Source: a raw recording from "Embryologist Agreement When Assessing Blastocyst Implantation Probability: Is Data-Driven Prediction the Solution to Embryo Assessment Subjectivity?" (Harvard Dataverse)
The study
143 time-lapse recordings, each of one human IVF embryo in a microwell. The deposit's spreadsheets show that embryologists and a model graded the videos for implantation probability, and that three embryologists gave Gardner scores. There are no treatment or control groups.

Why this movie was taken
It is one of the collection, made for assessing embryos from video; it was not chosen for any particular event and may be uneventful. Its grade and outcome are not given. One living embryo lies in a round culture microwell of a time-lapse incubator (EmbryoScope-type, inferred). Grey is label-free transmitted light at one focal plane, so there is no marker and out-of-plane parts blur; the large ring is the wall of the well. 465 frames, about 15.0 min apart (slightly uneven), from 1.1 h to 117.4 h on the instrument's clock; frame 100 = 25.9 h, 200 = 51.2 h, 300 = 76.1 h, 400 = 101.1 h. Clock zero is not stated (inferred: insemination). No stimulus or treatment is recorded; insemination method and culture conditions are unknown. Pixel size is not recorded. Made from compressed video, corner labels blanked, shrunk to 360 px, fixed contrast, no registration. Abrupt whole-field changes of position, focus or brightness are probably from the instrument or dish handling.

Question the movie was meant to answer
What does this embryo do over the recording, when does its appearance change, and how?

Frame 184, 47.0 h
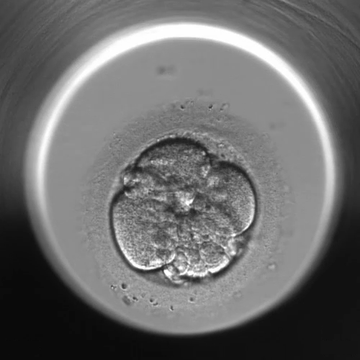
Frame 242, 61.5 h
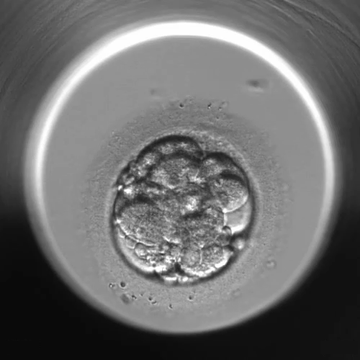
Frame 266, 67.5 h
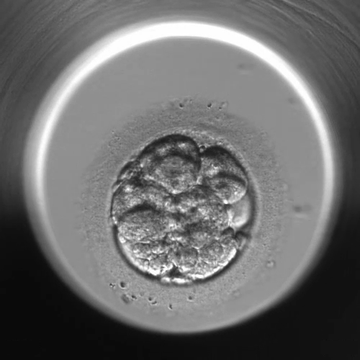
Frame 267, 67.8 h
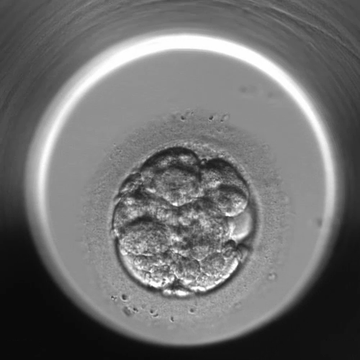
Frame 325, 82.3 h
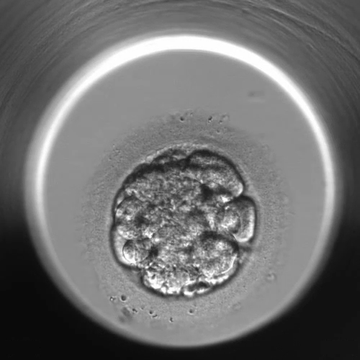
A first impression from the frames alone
Large granule-free compartments open as cells divide and persist for most of a day. One pale compartment appears at 55.2-56.0 h and another bulges at 57.1-57.5 h as the adjoining smooth cell divides; the granular daughter then sits beside a sharp clear crescent. The clear area narrows but is still present at 77.3 h. Human blastomeres are usually evenly granular, so cytokinesis may have separated organelle-rich from organelle-poor cytoplasm, giving either a polarized cell or an organelle-free cytoplast. Trapped fluid or a blurred cell remain alternatives. This is the most unusual structure in the movie.

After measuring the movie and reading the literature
Clear pocket beside a dividing human embryo cell
In one of four human embryos examined, a smooth clear bulge appeared as a cell divided and filled with granules within about half an hour, and a clear pocket then opened at the same edge and lasted about 20 hours; whether it holds granule-poor cell material or fluid cannot be told from these images.

The images cannot say whether the pocket holds cytoplasm or fluid. That needs a membrane, mitochondrial or DNA label, or focal planes, none of which is in this deposit's single-plane movie. What can be said is that one of the two claimed clear compartments is real, in one of four embryos, after one division.

At about 57 h a right-hand blastomere, granular to its edge, divides, and within one frame a smooth round bulge stands where granules had been. Texture there falls from 13-20 to 7-8 for two frames, then rises again as granules move in. The first bulge therefore does not persist. A second clear layer opens at frame 234, more than two hours later, as the granular daughter recedes while the outer contour stays put. Followed on a fixed track for 79 frames, it is smoother than the neighbouring cell in 77 and than the upper daughter in 74; its median texture is 6.8, against 15.5 and 14.5. Five frames are as rough as cells, the first six are too narrow to measure well, and after frame 296 only 9 of 17 are clearly smooth. Its area rises, falls and rises, so the report of simple narrowing is not right.

On the left flank the crescent is as textured as before (17.2 against 16.2) and contains vesicles: probably fragments or an overlapped cell.

My best guess is organelle-poor cytoplasm (0.5). The first bulge behaves like a bleb, the pocket's edge is shaded like a cell, and a clear zone around a granular centre is later seen inside one cell-like outline, thinning at compaction. Fluid is close behind (0.35): the blastocoel of this same embryo is just as smooth. A blurred cell is less likely (0.10), since overlap crescents elsewhere mostly keep grain, though one disc does not. Which cell owns the pocket, and whether bulge, pocket and late rim are one structure, is untested.

Nothing was projected or averaged. Compression could remove fine grain but would not spare the adjoining cells.

By eye, 0 of 3 other movies showed an equivalent at sampled frames; the automated search failed, so rarity is unknown.

The record does not mention the structure, and the associated paper was not found or read. The nearest work opened describes blebs and transient pseudo-fragments and day 3-4 vacuoles. What is left as new is the size, smoothness, timing and duration in a single embryo. Focal stacks from the incubator would be the cheapest next test.

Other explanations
1. Fluid inside or beneath a membrane (vacuole, or sealed between cells), about 0.35. For: as smooth as blastocoel fluid; straight sides moulded by neighbours; opens as the granular mass recedes. Against: brighter than medium and than the blastocoel samples; cell-like edge shading, though a thin wall round fluid could give this. Not excluded.
2. Out-of-focus or underlying granular cell, about 0.10. Against: sharp borders and smoother than a neighbouring cell in 77 of 79 frames; overlap crescents in the other movies mostly keep grain. For: such crescents are common, one JUBU_52 disc reads 6.7, and RYUT_1198 values (8.8-14.7) come close.
3. Open perivitelline space, about 0.03. Against: the pocket has its own convex border with darker space outside it (perivitelline discs mean 69-86 beside it).
4. Compression, focus or display artefact, about 0.02. Data are single frames with no projection or averaging; compression and shrinking to 360 px can erase fine grain, but neighbouring cells keep it in the same frames, and well background changes little at frames 223-226 (0.8-1.3 grey levels, against 22-24 in the embryo).
Left flank: fragments or an overlapped cell preferred.

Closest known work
Nearest: PMC11092204 (opened by keyword passages), a review of human embryo fragmentation reporting dynamic 'bleb-elaborations' of membrane and cytoplasm, with 'pseudo-fragments' no longer detectable later. Same: a bleb-like structure that later disappears. Differs: its electron microscopy shows fragments rich in mitochondria; the passages read do not describe a large granule-free pocket tied to one division. Left as new: only the size, near absence of grain, timing and about 20 h duration, in one embryo.
PMC9627164 (opened): day 3-4 vacuoles in 796 of 5,703 embryos (13.95%), some vacuole-containing cells joining compaction; nearest for the fluid rival. Differs: vacuoles there are nearly circular cytoplasmic inclusions; this pocket is angular and at the surface.
PMC8836137 (passages): links abnormal cytokinesis with blebs and fragments; no such pocket in passages read.
PMC12339001 (passages): unequal mitochondrial inheritance in Drp1-depleted mouse zygotes; different species, stage and perturbation.
PMC9237387 (passages): fluid cleavage cavities at cytokinesis in a mussel; different organism.
PMC7571684 (passages): refractile bodies as markers; a different structure.

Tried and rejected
A first texture measure in polygons barely separated clear from granular regions (clear 9.0-14.4; granular neighbour 10.9-15.7; same cell before 9.6-17.2). It was contaminated by bright borders and replaced by small discs with shading removed. Because the first discs were hand-placed, a fixed track over all 79 frames was run afterwards and agreed. Threshold segmentation of the clear area failed, giving pieces of at most about 50 px, so areas are eye-traced. The automatic search of all four movies mainly found perivitelline space. The disc labelled perivitelline space in a check was uncertainly placed and is not used. The reading that the first bulge simply persists was rejected. My earlier 0.6 for cytoplasm was lowered after the blastocoel control.

